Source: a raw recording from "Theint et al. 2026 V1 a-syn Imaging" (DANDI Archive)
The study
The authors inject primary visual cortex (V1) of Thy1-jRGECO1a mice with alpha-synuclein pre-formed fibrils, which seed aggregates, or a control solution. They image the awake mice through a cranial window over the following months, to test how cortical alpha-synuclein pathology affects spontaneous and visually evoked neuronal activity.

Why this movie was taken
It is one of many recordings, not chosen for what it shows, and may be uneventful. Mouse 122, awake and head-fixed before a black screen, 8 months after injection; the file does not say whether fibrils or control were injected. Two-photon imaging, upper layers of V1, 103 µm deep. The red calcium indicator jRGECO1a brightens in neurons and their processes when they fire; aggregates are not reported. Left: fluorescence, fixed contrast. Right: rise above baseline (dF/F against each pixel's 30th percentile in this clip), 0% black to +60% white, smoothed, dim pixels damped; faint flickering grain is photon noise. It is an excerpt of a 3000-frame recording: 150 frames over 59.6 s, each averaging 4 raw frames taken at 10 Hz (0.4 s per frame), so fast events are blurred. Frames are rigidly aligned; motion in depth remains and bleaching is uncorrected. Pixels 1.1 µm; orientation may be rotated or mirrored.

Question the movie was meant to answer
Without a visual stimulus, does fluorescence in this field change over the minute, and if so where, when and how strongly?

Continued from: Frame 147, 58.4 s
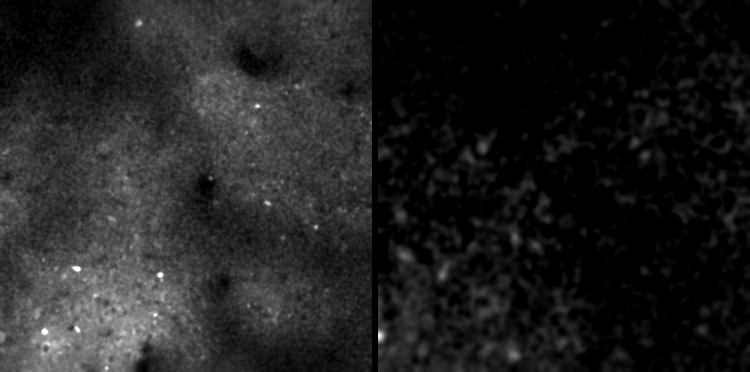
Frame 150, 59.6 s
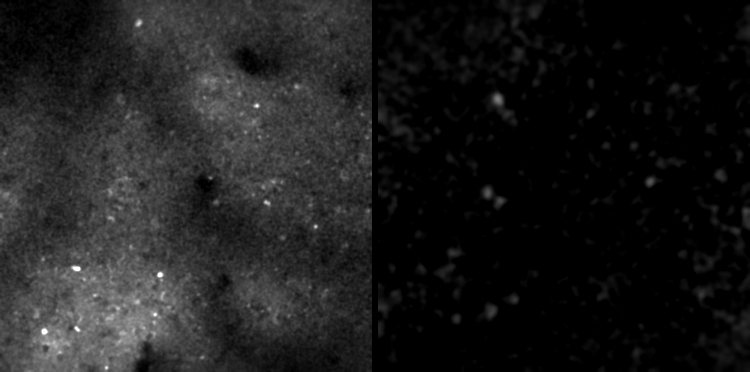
A neuron in the bright neuropil patch fired and then cleared its calcium. At 58.8 s its jRGECO1a signal reached the top of the scale in a ring roughly 15 µm across, more than 50% above its surroundings, then faded in the same place through 59.2 s to a faint remnant at 59.6 s. The indicator halves in under 0.2 s in these mice (PMC6181368), so this slower fall suggests a few further spikes. It lies at about the place of the ring seen at 8.0 s. The smaller cell near the patch's upper margin rose with it, held to 59.2 s and was lost by 59.6 s. The body at the field's edge halved by 58.8 s and was gone by 59.2 s, as a calcium transient would.

Neuropil was about 3% above baseline at 58.8 s, mostly in the bright patch, and about 3% below it across most tissue by 59.6 s. Shared input probably fell.

Over the minute, then, fluorescence does change without a stimulus: weak, recurring neuropil swings and brief, strong signals in a few cells. The tissue's fine structure was visibly disturbed mainly near 7 and 40 s, so movement probably explains a small part of this.

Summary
In superficial V1, spikes and strong synaptic input let calcium into neurons, and jRGECO1a brightens; the diffuse neuropil pools many axons and dendrites. Tissue began near baseline at 0.0 s. Neuropil then rose and fell irregularly, for example broadly raised at 16.4, 26.0, 44.0 and 51.2 s and low at 2.8, 14.0, 32.0 and 42.4 s, its minimum. Shared input, perhaps linked to arousal, probably drives this.

A few cells gave stronger signals. A soma in the small neuropil patch lit up at 1.2 s and most strongly at 13.6-15.2 s. A second, in the bright patch, fired repeatedly, most clearly at 14.8-16.0, 17.2-17.6, 23.2-24.4, 36.8-38.0 and 54.4 s. A cell at that patch's upper margin was active almost without a break from 22.0 to 26.8 s; a small soma on the ridge fired at 9.2 and 51.2-52.0 s, among others, and another bright-patch neuron at 58.8 s. Movement visibly disturbed the tissue's fine structure mainly near 7 and 40 s.

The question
Largely answered. Fluorescence does change without a visual stimulus. Neuropil across the field ranges from about 11% below to 9% above baseline, with steps of up to 10 points in 0.4 s and no trend over the minute. Ring-shaped somata and compact structures, mainly in the bright patch, its upper margin, the ridge and the small patch, rise by tens of percent, up to about 85%. The frames at 14.0, 25.2, 36.8-38.0, 42.4, 44.0 and 58.8 s show this best, against 0.0 s. Most of it is probably neuronal. The stable bright puncta do not follow the neuropil swings, as changes in illumination or absorption would require. The second soma's nucleus stays visible as a dark hole while its cytoplasm brightens and dims. Abrupt losses are no sign of movement, since the indicator halves in 0.11-0.18 s in Thy1-jRGECO1a cortex (PMC6181368). Small depth shifts of a few micrometres, common in awake mice (PMC7318612), may still affect fine neurites. Neuropil swings of similar size occur in other recordings of this mouse and in another mouse. Nothing here shows an effect of alpha-synuclein.

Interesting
First, two cells, the second soma and the one at the upper margin, are each clearly active in about a fifth of the frames while most of the field shows no comparable somatic signal. They are probably superficial pyramidal cells, since Thy1 lines generally miss GABAergic neurons (PMC6181368). Confidence is high for firing, moderate for identity. Fast volumetric imaging with a static second label, then post hoc staining, could test whether they receive privileged input.

Second, neuropil swings and somatic signals often separate: the 14.0 s soma shone amid low neuropil, and the steep rise at 50.8 s came without a convincing somatic transient. Over the minute the main cells follow the neuropil only weakly. Neuropil may mainly report incoming axons or deep cells' dendrites. Confidence is moderate. Pupil and running records with axon-targeted indicator would help.

Third, several very bright puncta persist throughout with little matching dF/F. jRGECO1a is known to accumulate in lysosomes, where it is bright but responds poorly (PMC4846379), so that is the likeliest identity; lipofuscin is possible. I am sure they are stable, moderately sure what they are. Spectral or lifetime imaging, LAMP1 and phospho-synuclein staining, and comparison with control-injected and indicator-negative mice could tell.

